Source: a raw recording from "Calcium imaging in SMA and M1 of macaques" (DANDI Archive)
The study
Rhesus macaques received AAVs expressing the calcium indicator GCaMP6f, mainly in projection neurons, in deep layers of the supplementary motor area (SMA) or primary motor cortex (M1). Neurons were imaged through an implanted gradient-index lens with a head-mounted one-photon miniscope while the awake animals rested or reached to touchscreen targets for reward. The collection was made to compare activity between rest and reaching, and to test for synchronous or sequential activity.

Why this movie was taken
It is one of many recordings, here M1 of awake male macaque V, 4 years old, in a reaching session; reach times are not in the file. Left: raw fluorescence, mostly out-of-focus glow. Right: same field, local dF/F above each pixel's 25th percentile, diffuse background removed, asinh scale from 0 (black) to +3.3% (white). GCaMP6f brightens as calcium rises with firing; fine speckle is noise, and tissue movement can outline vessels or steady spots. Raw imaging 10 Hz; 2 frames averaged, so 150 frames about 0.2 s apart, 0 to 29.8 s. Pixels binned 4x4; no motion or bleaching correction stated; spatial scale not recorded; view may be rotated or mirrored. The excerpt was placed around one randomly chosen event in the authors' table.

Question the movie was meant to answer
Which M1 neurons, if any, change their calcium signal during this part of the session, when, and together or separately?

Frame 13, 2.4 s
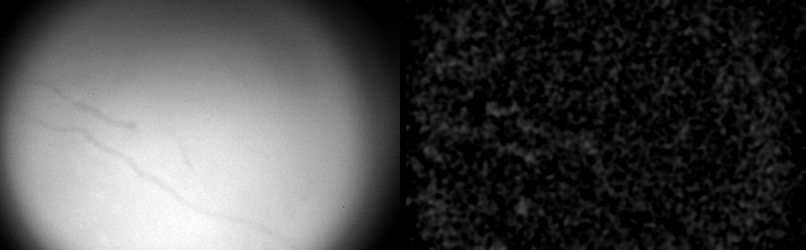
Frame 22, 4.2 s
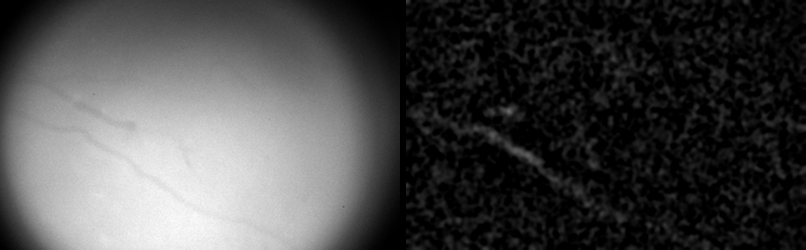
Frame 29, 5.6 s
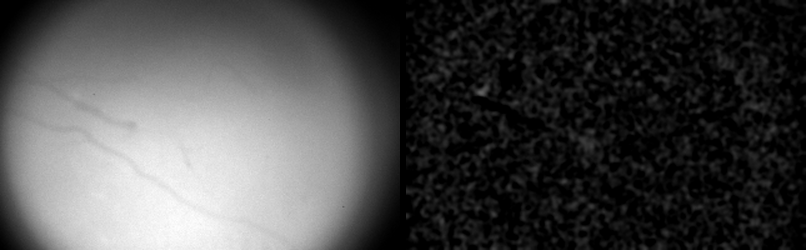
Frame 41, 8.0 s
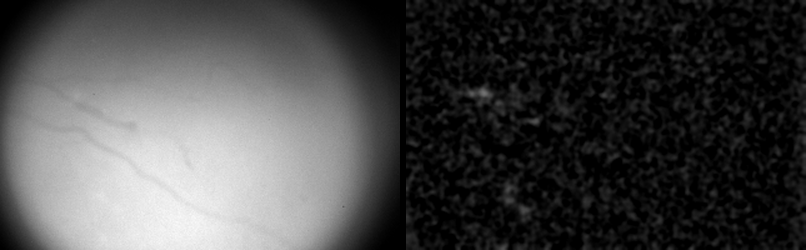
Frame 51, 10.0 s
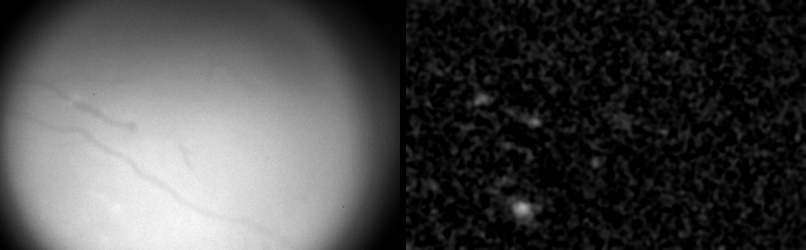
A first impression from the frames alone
The field rim lights up before or with tissue shifts, hinting at a whole-field fluorescence change hidden by background removal. Seen: in the dF/F panel a band of stronger speckle lines both sides of the lens rim, with a blacker margin outside it, at 2.4, 3.4, 6.8, 15.2, 15.8, 16.0, 20.2 and about 25.4-26.2 s. It forms clear arcs at 16.0 s and is weak or absent at 0.0, 0.8, 13.6, 17.0 and 19.4 s. In several cases it appears before the vessel outlines: 2.4 s before the 3.0 s shift, 6.8 s before 7.2 s, 15.2 s before 15.8 s. Inference: removing diffuse background would hide a uniform rise in the field but leave a step where tissue meets the dark margin, so the rim may report a global change. Candidates are pooled neuropil calcium before a movement, a drop in blood volume, or a small axial shift of scope against lens. A two-sided rim fits a global or axial change better than a purely sideways one. The lead times rest on sampled frames and faint speckle.

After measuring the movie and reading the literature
Hidden whole-field glow pulses produce the bright rim
In two clips from one monkey's motor cortex, the whole background glow rises and falls by a few percent, often every four to five seconds; image processing hides these pulses except at the lens rim, and whether nerve activity, blood or light causes them is untested.

What cannot be decided comes first. These files hold no reach times and no calcium-independent channel, so neither the source of the glow nor any tie to movement can be tested.

What is seen is clear. The raw glow over this patch of motor cortex swells and fades by about 3-5% of raw counts, with six peaks 3.8-5.0 s apart. The lens rim in the background-subtracted panel rises with 6 of 6 of them, frame by frame (r = 0.94, no lag), while the margin outside it darkens. Motion and magnification account for 26% of the rim signal and add only 2 points to what the glow explains; motion does explain the difference between left and right rims. An approximate model of the processing turned a uniform gain into bright rims and a dark margin, although weaker than observed. The rim is thus best read as a processing footprint of a real whole-field change. The glow itself is in the raw panel, so background removal did not make it.

The same animal's second clip repeats this (r = 0.97), with six sharp onsets mostly 4.2-4.4 s apart and one double gap. All five other clips fluctuate as a whole, two of them at rest, but the rim reports it moderately in two and not in two. The regular pulses are known only in this one monkey.

The reader's lead over tissue shifts is not established. Glow came first in 7 of 7 pulses at one threshold, but at a stricter one only 1 of 7 was followed by motion within a second, sideways position correlates at zero lag, and the second clip shows no lead.

I lean to pooled calcium in out-of-focus processes (about 45%) because the sharp rise and second-long decay suit GCaMP6f. Evidence against is real. Some pulses here last 1-2 s. Four visible cells do not follow the glow. Vessel contrast drops 1.3-2.1% per 1% of glow, and in 3 of 4 estimates this is more than light added in front of the vessels could cause, so blood or pressure changes probably contribute (about 35% as main cause). Light-source or screen effects remain possible.

The paper filters this background away and analyses accepted somata; I found no field-mean trace in the parts read. Fast endoscope background is well known, and the nearest result, synchronous neuropil in mouse striatum, has a tested origin where ours has none. This is a new case of a known kind, worth checking against the touchscreen record.

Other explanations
Blood volume or tissue pressure, about 35%, alone or mixed. For: registered vessel contrast falls as glow rises, r = -0.57 here and -0.49 in rec_16120193, strongest at about 0.4-0.8 s lag; partial p = 0.042 and 0.004-0.012. The drop is 1.3-2.1% per 1% raw glow. Unshaded light added in front of the vessels could lower contrast by at most about 1.5% per 1% (derived from the offset ratios), and 3 of 4 estimates exceed this. Residual motion blur could inflate them. Against: fast rise; macaque M1 intrinsic imaging peaks seconds after movement, though that paper also reports quick vessel changes.

LED drift or stray screen light, about 10%. For: pixel slopes nearly proportional to means (r = 0.99), flat map. Against: pure gain should not lower vessel contrast; decay is gradual; rest clips also fluctuate. Not excluded.

Axial shift or defocus, about 7%. Against: magnification sd 0.05%, no correlation with rim. For: blur term correlates with glow here (0.35); not in rec_16120193 (0.01).

Lateral motion as cause of the rim, about 3%: it adds 0.02 to R2 beyond glow, though it does correlate with glow at zero lag.

Data handling: the rim is produced by the excerpt makers' background removal; the glow is not, since it is in the raw panel at one fixed contrast. Averaging two frames limits timing to 0.2 s. Excerpting gives only about six cycles, too few to prove periodicity, and the window was chosen around a cell event. Unknown gamma inversion alters amplitude, not timing. Trend 0.11% per clip, saturation 0.01%, no repeated frames.

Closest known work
Nearest: PMC6338468 (opened, passages), mouse striatal cholinergic GCaMP6s microendoscopy. Same: field-wide synchronous one-photon background distinct from single somata, argued to be physiological. Differs: species, region, cell type; its origin was tested in slices, ours is untested.

PMC5871355, CNMF-E (opened, passages): endoscope background fluctuates fast and exceeds cell signals; out-of-focus light, neuropil, blood, bleaching and z-drift named as sources. No macaque reaching in the passages read.

PMC10622145 (opened, passages): macaque M1/PMd intrinsic imaging in reach-to-grasp. Same: movement-locked optical and vessel changes, brief onset artefact. Differs: reflectance, mostly slower.

PMC8211867 (opened, passages): macaque motor cortex GCaMP during reaches; two-photon, widefield for landmarks.
PMC8382832 (opened, passages): macaque V1 miniscope with CNMF-E; no global signal found there.
PMC4956408 (opened, only references matched; abstract): widefield GCaMP6f in macaque V1.

What is left as new: regular whole-field pulses in two M1 clips of one macaque, and the rim as their trace after background removal.

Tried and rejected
General lead of glow over motion: 7/7 at 0.3 px, but 1/7 at 4 sd, zero-lag dx correlation and no repeat in rec_16120193.
Magnification cause: r = -0.01 with rim.
Leakage from four resolved cells: r = -0.24 to 0.04; cells in the second clip not tested.
Strict periodicity in the main clip: autocorrelation only 0.40 at 4.4 s, against 0.69 in rec_16120193; an automatic onset finder missed the 20 s pulse and added a small one at 18.4 s.
Settling gamma: shot noise is most linear at 1.0 although 1.3 is stated, so amplitudes are a range.
First decoding script failed on a missing module.
Not possible here: reach alignment, reference channel, original full recording.

